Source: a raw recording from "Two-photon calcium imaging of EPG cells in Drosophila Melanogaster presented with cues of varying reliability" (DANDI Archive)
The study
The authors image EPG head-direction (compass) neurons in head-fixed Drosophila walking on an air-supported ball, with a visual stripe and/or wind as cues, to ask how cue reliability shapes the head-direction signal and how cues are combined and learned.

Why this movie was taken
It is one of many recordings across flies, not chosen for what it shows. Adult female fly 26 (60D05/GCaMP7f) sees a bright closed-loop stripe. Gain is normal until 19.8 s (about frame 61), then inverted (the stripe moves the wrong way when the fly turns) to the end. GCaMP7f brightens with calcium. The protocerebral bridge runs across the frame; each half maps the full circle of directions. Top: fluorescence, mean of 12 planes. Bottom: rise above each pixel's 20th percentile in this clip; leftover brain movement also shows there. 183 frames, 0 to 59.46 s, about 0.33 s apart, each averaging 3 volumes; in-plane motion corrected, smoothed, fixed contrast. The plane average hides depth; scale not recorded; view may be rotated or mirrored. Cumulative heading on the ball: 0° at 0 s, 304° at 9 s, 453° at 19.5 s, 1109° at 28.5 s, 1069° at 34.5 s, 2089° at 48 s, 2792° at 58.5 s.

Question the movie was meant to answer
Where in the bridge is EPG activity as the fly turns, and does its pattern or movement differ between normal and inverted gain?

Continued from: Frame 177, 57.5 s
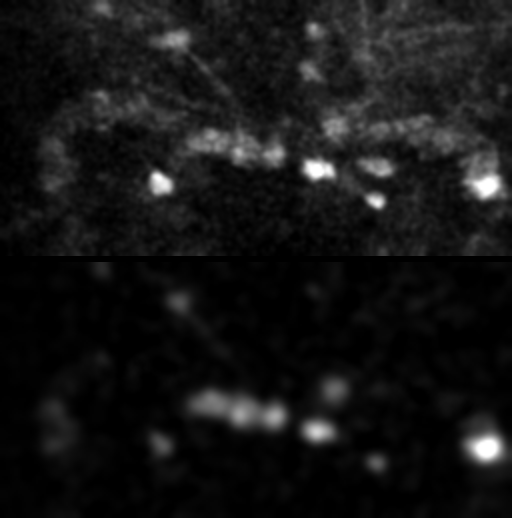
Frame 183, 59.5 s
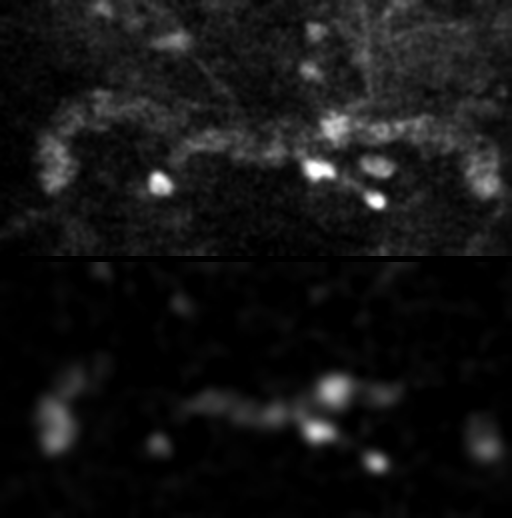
The compass hands its heading signal across the seam again, ending where another backward circuit would place it. After 57.8 s the brighter half's lateral tip and its partner's medial glomeruli lose calcium, briefly spreading in the original direction at 58.2 s. By 58.5 s activity is dim and scattered along both arms. From 58.8 s it gathers in the brighter half's innermost glomerulus and the partner's lateral end, and strengthens by 59.5 s. The fly is still turning fast in its usual direction, 140° between 57 and 58.5 s, which with these sites already rising at 57.8 s favours a slow backward handover. Residual calcium in the old positions fits slow decay or incomplete competition.

The cell body near the midline dims as its smaller neighbour brightens, repeating the earlier seam-crossing order.

Over the whole movie, inversion leaves a largely single, twice-mapped bump but reverses its relation to turning. Before 19.8 s the bump advanced with heading about one for one. Afterwards, across more than six turns of the fly, its position keeps returning to the value predicted by heading with its sign reversed, interrupted by holds and a few forward steps. The inverted stripe therefore mostly governs the compass, with PEN drive perhaps behind the holds.

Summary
EPG neurons keep one compass bump, seen twice because each bridge half maps the full circle. From other work, recurrent excitation and inhibition sustain it, while PEN neurons and visual inputs move it. At normal gain both copies advanced with the fly's turn about one for one: roughly 290° by 9.1 s as heading rose 304°. They held near 11 s, sharpened by 14.4 s, then ran backward at 18–19.9 s, before the recorded inversion and only partly explained by a 20° turn back. Under inverted gain the bump held while the fly turned, stepped forward (22.9 s), then followed the turn backward (24.2–28.4 s). It rocked until 35.9 s, concentrated at the seam, stuck for over two seconds, swept backward (39.2–40.2 s), stuck again and stepped forward (43.8 s). Backward sweeps then dominated, including a full circuit at 52.6–57.5 s, in which bump and heading each turned about 380° in opposite senses. Throughout, the two copies moved together, and activity usually re-formed as one heading after broad or divided states.

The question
Yes for this fly. Position is clear: paired bumps travel along both halves and re-enter at the seam (0, 14.4 and 46.1 s). Form changes little: broad and compact bumps occur under both gains (4.9 and 14.4 s; 35.9 and 44.4 s). Bump concentration is only somewhat lower after inversion (median 0.62 against 0.72), as the fly turns over twice as fast. Movement differs strongly. Bump position locked to heading at normal gain (vector strength 0.84). After inversion it locked to sign-reversed heading (0.63, against 0.19 for heading itself), with a slope of about minus one over more than six turns. The bump therefore mostly follows the inverted stripe over PEN drive. Tracking is jerky: it stalls for two to three seconds while the fly turns 150–200° (36.6–38.9, 40.2–43.1 s), then catches up. The forward steps at 22.9 and 43.8 s are probably short-way jumps back to the stripe; that at 36.3 s has no clear path, and the move at 49.3 s was probably backward, since the middle glomeruli lit briefly. The normal-gain reversal remains unexplained. In four other flies the preferred sign flipped between gains in three, clearly in one.

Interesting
1. Activity often lingers at or near the seam, then steps away (6.5–8.2, 24.8–28.4, 36.6–39.2, 46.1–49.0, 52.9–55.2 s). The fly was turning through these holds, so pausing is not the cause. Overlapping map ends, a preferred ring position, or a weaker stripe signal at some azimuths (a related rig lacks one panel behind the fly, PMC9729112) could each do it. Sure of the pattern, unsure of the cause. Test: compare bump speed with turning speed at each position, in darkness and with the stripe, alongside ellipsoid-body imaging.

2. The cell body near the midline repeatedly peaks before its smaller neighbour as the bump goes backward (28.4, 50.6, 55.5 s); when it crossed forward at 8–9 s the smaller one peaked first. Somatic calcium outlasts bridge activity. They may be neighbouring EPG neurons with slow somatic clearance. Fairly sure of the order, less of identity. Test: trace single cells and cross-correlate soma with glomeruli.

3. Bump width and peak vary greatly (broad at 4.9 and 35.9 s, compact at 14.4 s). The bump is less concentrated when it moves faster (rank correlation −0.45), so blur explains part, but not 4.9 s, when the fly was turning slowly. Weaker drive or certainty may act there. Low to moderate confidence. Test: faster volumes, regressing width on turning and walking speed.

